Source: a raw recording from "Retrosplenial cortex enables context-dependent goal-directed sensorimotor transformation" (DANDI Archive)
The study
Thirsty head-fixed mice learn to lick for water after a brief single-whisker deflection, but only during one of two background noises; licking after a tone is always rewarded. The authors ask how context changes cortical activity between sensation and movement.

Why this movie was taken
It is one of many sessions pairing imaging with a blue laser aimed at one site per trial, to excite inhibitory neurons (VGAT-ChR2 line, inferred). Widefield dF/F of the left dorsal cortex through the skull; jRGECO1a brightens with neuronal population calcium. Anterior right, lateral up, midline at the bottom; 27.8 µm pixels, 0.1 s per frame. Four 5 s trials are joined, so the picture jumps at 5, 10 and 15 s. All have brown noise (whisker not rewarded) and no lick response. Laser: 1-2 s and 16-17 s at a control site just off the left edge; 6-7 s at x 94%, y 46%; 11-12 s at x 61%, y 46%, near the approximate tongue/jaw S1 position. The whisker is deflected only at 11 s; the other trials have no stimulus. Limits: single cells are unresolved; blood volume and movement alter brightness; blue light on jRGECO1a can cause a bright artefact; other movements are unlisted; top right is outside the brain.

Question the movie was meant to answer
Does cortical fluorescence change with laser site or whisker deflection, where and when?

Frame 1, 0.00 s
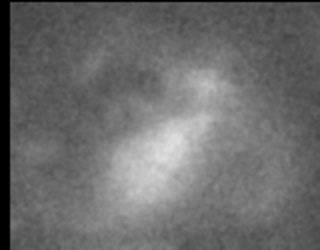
We are looking down on the left dorsal cortex of an awake, thirsty mouse, from midline areas out to lateral sensory cortex. Excitatory neurons there drive one another across areas, and local GABAergic interneurons restrain them. In mice, a whisker deflection normally reaches barrel cortex by way of the brainstem and thalamus, then spreads to secondary somatosensory and motor areas. jRGECO1a reports the summed calcium of these populations, including their neuropil, so spiking and synaptic input are blended and no single cell stands out. The experiment asks what changes when blue light excites the presumed VGAT-ChR2 interneurons, which should silence nearby pyramidal cells, and whether a whisker deflection that goes unrewarded in this context still engages cortex.

Neither laser nor whisker stimulus has been delivered yet, but the cortex is not quiet. Fluorescence is raised along an oblique band through central cortex, running from posteromedial to anterolateral, with a weaker patch at its lateral front end, while more posterolateral cortex is dimmer. From its position the band probably covers limb and trunk sensorimotor cortex, so posture or limb movement could be driving it; spontaneous activity or a blood-volume change could also contribute. One frame cannot separate these, but later responses must be judged against this uneven, ongoing activity.

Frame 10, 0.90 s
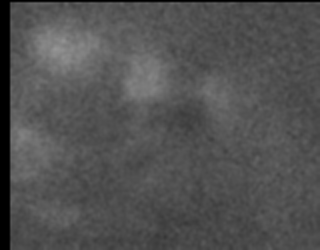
Activity in central cortex ends within about half a second, with no stimulus or laser to account for it. The band first contracts to its posteromedial part, which peaks around 0.2 s while the rest fades. It then dims quickly and is nearly gone by 0.6-0.8 s. Blood volume usually changes more slowly, so this favours a neuronal burst, probably in limb or trunk sensorimotor cortex. jRGECO1a's own decay takes a few hundred milliseconds, so firing may have dropped sooner than the signal.

As the burst fades, weaker patches emerge in posterolateral cortex, lateral central cortex and at the posterior edge, while the anterolateral one persists. They arise in separate places rather than as one advancing front, which suggests shifting network activity. The posterolateral patch may be near auditory cortex, but a link to the noise is a guess. Just medial to the anterolateral patch, cortex darkens close to the site the laser will target at 11 s, so a dip there need not mean optogenetic silencing.

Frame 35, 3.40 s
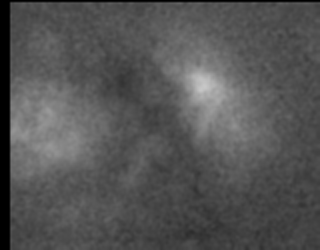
Posterior, probably visual, cortex loses activity abruptly once the laser starts at the control site just behind it. By 1.1 s a two-lobed trough lines the posterior edge around a spared posteromedial island. It partly refills at 1.2 s, deepens again as a single dip at 1.3-1.5 s, is much shallower by 1.7 s and has gone by 2.2 s. In other recordings of this mouse and of two further jRGECO1a mice, posterior cortex also falls within about 0.1 s of each no-stimulus control pulse, whereas a calcium-insensitive tdTomato mouse shows no such fall. A neuronal effect of the laser is therefore likely, and the known light artefact would brighten jRGECO1a (PMC4846379). Scattered light may drive interneurons in this cortex. Alternatively the mouse may see the flash: brief visual stimuli can evoke 5 Hz oscillations in mouse visual cortex (PMC12894671), which would suit the dip, refill and second dip, and recovery before the light ends.

Posterolateral cortex, near the auditory area, bursts beside the trough, reaching almost 4% at 1.5 s before fading; its trigger is not recorded. Posterior cortex rises above its surroundings only from about 2.6 to 3.4 s, rather late for simple rebound. Meanwhile anterolateral cortex waxes, shrinks to two foci, then surges into a broad band reaching anteromedially, probably ongoing sensorimotor activity near the 11 s target.

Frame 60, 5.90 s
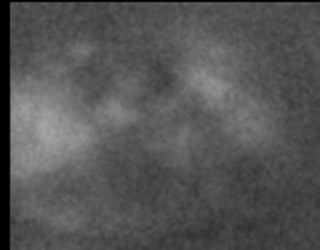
Sensorimotor cortex completes its surge as a brief, widely shared event and then shuts off. By 3.8 s activity arcs from lateral central cortex through the anterolateral focus to anteromedial cortex, around a dimmer centre, with a separate posteromedial patch. By 4.2 s the arc has gone, while a small central focus appears inside it. Such joint activation fits linked somatosensory and motor areas during a movement, though none is recorded here. The same lateral central-to-anterolateral territory surges again at 4.9 s, to about 3%, as the first trial ends, so these bouts can recur within a second.

The new trial, from 5 s, starts in a different state. A lateral central focus, possibly in whisker cortex, is active without a deflection. Posterior, probably visual, cortex then brightens strongly, and by 5.9 s the anterolateral-to-anteromedial band has re-formed, suggesting a recurring network pattern.

At 5.5 s cortex beside the posterior midline dips for little more than one frame and is nearly back by 5.6 s, before the laser. So brief and local an event could be a short pause in firing, but brain movement or a midline vessel could also contribute. The 6 s laser will meet frontal and posterior cortex that are both already active.

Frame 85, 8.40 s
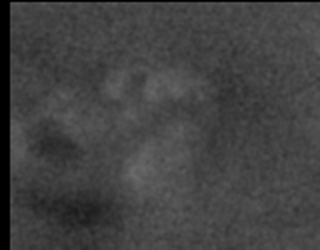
Frontal and sensorimotor cortex loses activity as the laser comes on, as expected if blue light drives VGAT interneurons to silence nearby pyramidal cells. The trough is deepest and widest at 6.1 s, replacing most of the anterolateral-to-anteromedial band and reaching far behind the target, probably because lost frontal excitation quiets connected areas. It is not steady: an anterolateral focus extinguished at 6.1 s re-emerges at 6.2-6.4 s, the trough nearly fills at 6.5-6.6 s, then deepens again from 6.7 s. It has gone by 7.2 s with no frontal overshoot. In another recording of this mouse, a laser at the same site gives a shallower trough in similar cortex that also lifts soon after light-off, which supports a laser effect. A bright spot at the anterior edge rises with the light and fades after it in both, so it is probably the light artefact and could mask inhibition at the target itself.

Posterior, probably visual, cortex stays active, peaking near 6.7 s; because its rise preceded the laser, light need not have caused it. Lateral central cortex activates from 7.2 s, right after the light ends, and peaks near 7.5 s. It could be regaining withheld drive or resuming spontaneous activity, as an anterolateral focus does by 8.1 s. By 8.4 s posterior cortex has dropped into unlit troughs.

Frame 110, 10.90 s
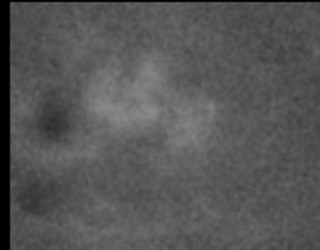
Posterior, probably visual, cortex swings repeatedly between low and high activity without laser or whisker stimulus. Its troughs lift by 8.8 s, a broader one follows at 9.2 s, and its lateral part brightens by 9.6 s. In the new trial a deep trough builds from 10.0 to 10.3 s, reaching the bottom of the display range, then largely recovers by 10.9 s. Such swings suggest local populations falling silent and re-firing together, as in quiet wakefulness in mice, although brain movement could contribute. Cortex can therefore reach these levels without light. However, these unlit falls build over several tenths of a second, unlike the abrupt, much wider fall just after the laser came on at 1 s.

Anterolateral cortex at the coming laser target also starts the trial in a trough, about -1.5% at 10.0 s, which fills by 10.2 s; frontal dips thus occur unlit too.

Lateral central cortex, possibly barrel cortex, keeps forming short-lived foci. By 10.9 s it has become broadly active, alongside a separate patch at the target, perhaps because the mouse is whisking or moving its face. Sensory cortex thus enters the whisker test already excited, so a later rise could be ongoing activity, and a fall could be its natural end.

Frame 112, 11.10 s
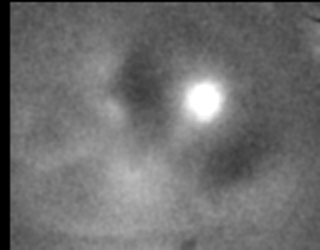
Sensory cortex responds within about 100 ms of the laser and whisker onset, and the two effects overlap. At 11.0 s the broad lateral central activity condenses into a sharper, brighter focus, probably barrel cortex answering the whisker, since it lies where deflections evoke a focus in laser-free trials of this mouse. Because this cortex was already rising at 10.9 s, part of the focus could be ongoing activity being trimmed. By 11.1 s the focus has weakened instead of spreading forward.

Cortex on two sides of the target darkens: between the target and the focus, where neurons had been active at 10.9 s, and more anteromedially, probably in motor cortex. Driven interneurons may be silencing pyramidal cells there and withdrawing excitation from connected areas. The intense signal at the target is mainly the light artefact, so inhibition at the site itself is hidden.

Medial and posteromedial cortex meanwhile brightens broadly by 11.1 s. Its peak lies away from the target, so scattered light alone is a poor explanation. Sharp features appear along the brain edge in the same frame, showing a slight brain shift, so a body movement is likely involved, perhaps triggered by the deflection; whisker-evoked spread could add to it.

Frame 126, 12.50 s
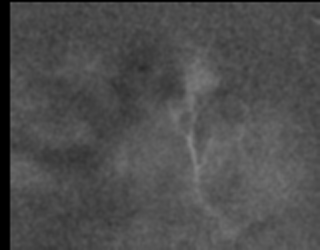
Two cortical regions flanking the laser target stay darker than their surroundings for the whole pulse, as expected if driven interneurons hold pyramidal cells down. A widespread rise at 11.1-11.4 s lifts them too, probably with a body movement, since the oblique limb and trunk band forms posteromedially within it, strongest around 11.4 s. As this fades, the posterolateral region, probably somatosensory, and the anteromedial one, probably motor, fall below baseline by 11.6 s and are deepest at 12.0 s. Cortex just anterior to the target darkens less, so loss of excitation to connected areas probably adds to local inhibition; in mice, photoinhibition spreads beyond the light in this way (PMC6892606). Another mouse, with a laser slightly more medial, shows a similar posterolateral trough.

Both regions recover by 12.3 s, too fast for blood volume alone. Anteromedial cortex overshoots, reaching about 2% against 0.5% before the pulse, which fits the rebound firing known after photoinhibition (PMC6892606), though movement could contribute. The posterolateral region shows no overshoot. No separate whisker response spreads into the suppressed regions.

A branching surface vessel draining past the target emerges by 11.9 s and brightens after laser offset. Its blood probably absorbs less light, perhaps because a vein carries more oxygen or has narrowed; slight brain movement is another explanation.

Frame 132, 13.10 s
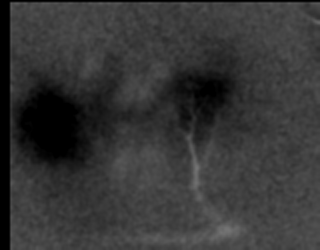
Two cortical regions darken strongly although the laser has been off for more than half a second, so direct silencing by light is unlikely. Posterior, probably visual, cortex drops at 12.6 s, partly recovers within 100 ms, then sinks from 12.8 s until it reaches the bottom of the display range. The fast first dip resembles earlier unlit ones and suggests populations falling silent together; the sustained phase could also include blood volume.

The former target was still slightly bright at 12.5-12.6 s, but tissue at its medial edge darkens by 12.7 s, and the trough widens around the vessel's upper branches by 13.1 s. Driven interneurons may have dilated local arterioles, or blue light itself may have done so, as it does in mice without any opsin (PMC5290324); extra blood absorbs fluorescence. A late neuronal pause is also possible. The vessel's contrast is highest from 12.7 to 13.1 s and it joins a brightening strip along the midline. This supports a vein carrying better-oxygenated blood toward the sagittal sinus. Between the troughs, weak lateral and posteromedial foci come and go, so cortex is not uniformly silent.

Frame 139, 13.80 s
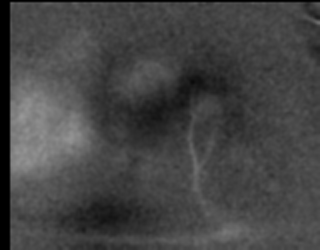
Posterior, probably visual, cortex swings from a deep trough into strong activity in about half a second. The trough shrinks steadily from 13.1 s and is nearly gone by 13.4 s. The same cortex is bright by 13.6 s and brighter still at 13.8 s. So fast a reversal suggests neurons resuming firing together after a shared pause and makes blood volume, which I had allowed for the sustained phase, an unlikely main cause.

Cortex around the former target darkens further until 13.2 s, stays dark until 13.5 s, then lightens by about 1% within 0.1 s. That is faster than dilated arterioles usually refill and drain, so a late neuronal pause now looks likelier, with blood perhaps contributing. Its remnant curves around a recovering core and extends posteromedially. Behind it, a lateral central focus, possibly barrel cortex, peaks near 13.7 s, more than two seconds after the deflection and so probably spontaneous or movement-related. A trough near the posterior midline comes and goes within tenths of a second, while the presumed vein fades only slightly, as a slower vascular signal should.

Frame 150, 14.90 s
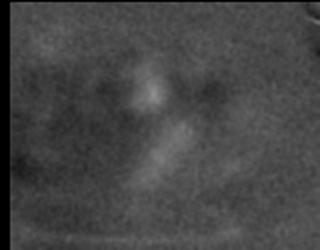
Cortex around the former target regains activity, which fits a neuronal pause ending better than blood draining. The remaining trough shrinks to a compact patch just lateral to the target by 14.0 s. It is largely gone by 14.2 s, when cortex at the target itself brightens; that is over two seconds after the laser, so probably spontaneous firing rather than direct rebound. The presumed vein fades more gradually and is barely visible by 14.7 s, as a vascular after-effect would.

Posterior, probably visual, cortex stays strongly active until 14.0 s, then loses most of its signal within 200 ms. A fading oblique strip outlasts the rest, while medial troughs form beside it, continuing its unlit swings.

After a quiet moment at 14.7 s, with only a far posterolateral focus clearly active, lateral central cortex and an oblique central band activate by 14.9 s. The band resembles the one at the start, probably limb or trunk sensorimotor cortex, so spontaneous or movement-related patterns recur without a new stimulus.

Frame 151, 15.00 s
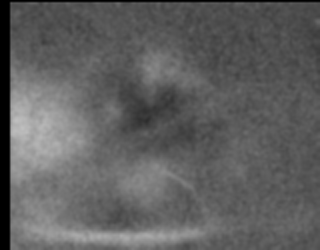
Cortex is in a different state because a new trial begins here, so the contrast with 14.9 s is not a change within 100 ms. Posterior, probably visual, cortex is already strongly and broadly active, brightest near its posterior edge, a full second before the laser reaches the control site just beyond. Part of any drop there at 16 s could therefore be the natural end of this activity, so the repeat starts from an unfavourable baseline.

Lateral central cortex, possibly barrel cortex, is mostly quiet, with a dark trough reaching anteromedially. Weak activity persists along its lateral edge and in a posteromedial patch, so activity is unevenly shared between areas.

A thin surface vessel and the midline strip, probably over the sagittal sinus, are bright without light in this trial. The vessel is a different, more posterior branch, running obliquely from posteromedial cortex toward the midline, while the branch that brightened beside the 11 s target shows no such signal. Changes in blood oxygenation or volume, or slight brain movement, could explain it. The midline strip clearly brightens without light, so it is weak evidence of a laser effect; the earlier brightening of the branch beside the target could still be one.

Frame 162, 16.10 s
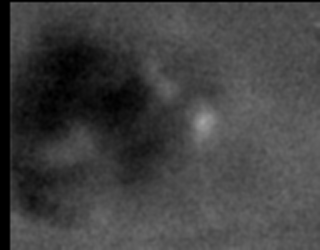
Posterior and lateral central cortex abruptly lose activity just after laser onset. Posterior, probably visual, activity had already waned from 15.0 to 15.9 s. Meanwhile the lateral central-to-anterolateral band surged by 15.2 s and stayed strong, with shifting foci, probably ongoing sensorimotor activity.

From 15.9 to 16.1 s, most of that band collapses and posterior cortex falls by more than 2%, far faster than its earlier decline. The trough resembles the one at 1.1 s: two dark lobes around a less affected posteromedial island. This time it reaches farther into lateral central cortex. These two laser-onset falls are the most abrupt widespread ones in posterior cortex so far, so coincidence is unlikely and the laser probably causes them. Interneurons driven by scattered light could silence cortex near the edge and withdraw drive farther away. A visual response to the flash could instead suppress surrounding cortex and spare the island. One trial pair cannot separate these. A drop this fast strains jRGECO1a's decay, so calcium was probably already falling at onset.

One compact focus persists near the former 11 s target, probably residual orofacial sensorimotor activity, since this laser is aimed elsewhere. The oblique vessel and the midline strip fade over several tenths of a second, leaving oxygenation, blood volume or slight movement possible.

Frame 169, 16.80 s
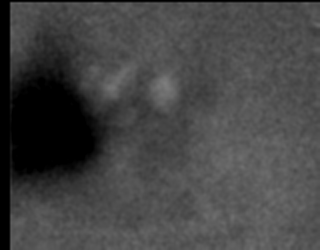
Posterior, probably visual, cortex rises and falls in step with the time since laser onset, then settles into the largest trough of the movie. It lightens at 16.2 s, darkens at 16.3 s and lightens again at 16.4 s. The first trial's dip also eased at 0.2 s and deepened again at 0.3 s, so this timing is probably set by the laser. It suits the roughly 5 Hz oscillation that mouse visual cortex can show after a brief visual stimulus (PMC12894671), and driven interneurons could also start a network rhythm; movement may add to it.

From 16.6 s the trough persists and grows, reaching the posterior edge beside the control spot by 16.8 s, where it lies at the bottom of the display range. That location and persistence fit inhibition by scattered light. However, the first trial's dip was already fading at this stage, so the later phase varies between trials and may depend on ongoing state.

The sensorimotor band's collapse at 16.1 s was only an interruption: it surges again at 16.2 s and is gone by 16.6 s. Two lateral central foci, possibly in whisker cortex, then emerge beside the trough, while frontal cortex stays steady, so the loss is regional.

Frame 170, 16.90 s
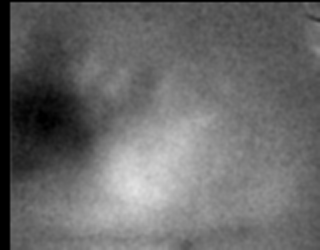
Medial and central cortex switches on together within 100 ms, while the laser is still lit and no stimulus has been given. Activity forms a broad oblique band, strongest posteromedially and reaching toward anterolateral cortex. It closely resembles the band at 0 s and, more loosely, the weaker one at 14.9 s, so the same network, probably limb and trunk sensorimotor cortex with neighbouring parietal areas, may be engaged again by a body movement. Nearly all cortex also brightens by about 1%, and sharp features appear at the anterolateral edge of the brain and along the midline. These suggest that the brain shifted slightly, so movement probably adds to the signal, although it would not easily produce so smooth and regional a peak.

Posterior, probably visual, cortex is lifted along with the rest, leaving only a small core still very dark. Relative to other cortex its trough is at least as deep as at 16.8 s, about 3%, so it has not clearly recovered and local suppression may still be holding under the light. The more anterior of the two lateral central foci disappears and the other fades, so activity moves medially rather than simply growing.

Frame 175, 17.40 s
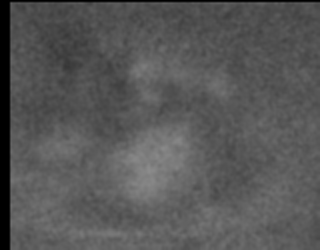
Limb and trunk sensorimotor cortex, judging by position, finishes its burst as a compact event and then winds down. The band peaks at 17.0 s, when its anterolateral end overtakes the posteromedial part that led at 16.9 s, perhaps because forelimb neurons join hindlimb and trunk neurons during a body movement. A separate anteromedial patch, probably motor cortex, brightens with it, as expected of linked areas. The band then fades smoothly to a faint remnant by 17.4 s, so firing probably fell soon after the peak while jRGECO1a decayed. It outlasts the sharp features at the brain edge, so brain shift alone does not explain it. Because its rise preceded laser offset, it is not rebound from inhibition ending.

Posterior, probably visual, cortex regains much of its signal at 17.0 s, as the light goes off, and matches the rest of cortex again by about 17.3 s, without overshoot so far. This timing fits release from a laser-driven suppression, although the first trial's dip refilled under the light and the movement-like burst may have helped here. A brief lateral central trough at 17.3 s gives way to weak lateral and anterolateral foci, probably spontaneous activity returning.

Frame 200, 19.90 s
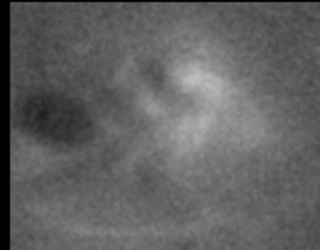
Posterior, probably visual, cortex and frontal sensorimotor cortex swing in opposite directions after the laser, with no stimulus. Posterior activity at 17.6-17.8 s gives way to a trough by 18.1 s, while a chain of lateral central to anterolateral foci fades and re-forms by 18.6 s. At 19.1 s posterior cortex is strongly active and a deep trough runs from anterolateral to anteromedial cortex. By 19.9 s this has reversed: the frontal band surges around a dimmer centre, as at 3.8 s, while posterior cortex holds a compact, deep trough. Shifting thalamocortical drive or a movement could produce this alternation; blood volume alone is probably too slow.

The unlit frontal trough overlaps the one seen under the frontal laser, but it is smaller than that trough at 6.1 s and largely spares anterolateral motor cortex. Frontal dips therefore occur without light, so one trial cannot prove silencing, but they do not reproduce the whole laser-locked loss. A thin surface vessel is visible from 18.2 to 19.5 s. It is the oblique branch seen at 15.0 s, not the one beside the 11 s target, so it says little about whether that branch brightened because of the laser.

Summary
Excitatory neurons link visual, somatosensory and motor cortex, while GABAergic interneurons restrain them; jRGECO1a reports their pooled calcium. Over four trials without licking, ongoing activity was large. A central band, probably limb and trunk sensorimotor cortex, was active at 0, 11.4 and 16.9-17.0 s, and weakly at 14.9 s. A frontal sensorimotor arc surged around a dimmer centre at 3.8 and 19.9 s. Posterior, probably visual, cortex alternated between strong activity and deep troughs, with and without light.

Each laser site also had its own loss. Both control pulses were followed within about 0.1 s by an abrupt posterior fall (1.1 and 16.1 s) with two lobes around a spared island. With the laser on frontal cortex, a trough replaced the anterolateral-to-anteromedial band, deepest at 6.1 s, fluctuating, and gone by 7.2 s. With the laser near tongue/jaw cortex, two flanking regions stayed darker than their surroundings from 11.1 to 12.0 s, as expected if interneurons silenced pyramidal cells and connected areas lost drive; frontal cortex then overshot at 12.3 s. Other troughs followed without light (12.6-13.5 s).

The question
Largely for the laser, not for the whisker. Fluorescence fell in different places for different sites, within about 0.1 s. The two control-site falls were the most abrupt widespread posterior ones in the movie. Posterior cortex also fell after no-stimulus control pulses in other jRGECO1a recordings, but not in a calcium-insensitive mouse, so the effect is probably neuronal. Whether scattered light excites interneurons or the mouse sees the flash is open; so the control pulses are not neutral. The frontal trough recurred, more weakly, at the same site in another recording of this mouse; an unlit one at 19.1 s overlaps it but is smaller. The paired suppression at 11.1-12.0 s is clear, although the whisker was deflected too. Light artefact hides the targets. A focus at 11.0 s lies where whisker deflections activate this mouse's cortex and is probably barrel cortex, but that cortex was already active at 10.9 s, and a movement-like rise followed.

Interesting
1. After both control pulses, posterior cortex fell, partly refilled at 0.2 s and fell again at 0.3 s. This could be a roughly 5 Hz visual cortex oscillation started by seeing the light, or interneuron-driven. Fairly sure it is laser-locked, unsure why. Repeat with the light shielded from the eyes, and in opsin-negative jRGECO1a mice, while recording spikes.

2. Cortex around the 11 s target darkened after light-off (12.7-13.5 s), then largely recovered by 14.2 s, while a vessel branch beside it brightened from 11.9 s, peaked near 13 s and faded by 14.9 s. It could be a delayed network pause, with light-driven arteriole dilation oxygenating the draining vein. I am unsure, and the timing may be chance. Repeat the pulse without whisker deflection in opsin-negative and VGAT-ChR2 mice, imaging blood volume and oxygenation alongside spikes.

3. The oblique band recurred across trials, and at 16.9-17.0 s its peak moved from posteromedial to anterolateral cortex. This could mark body movements recruiting trunk and hindlimb, then forelimb, neurons. Fairly sure it recurs, unsure of its cause. Align many events to limb and body video, and map these areas by touch.

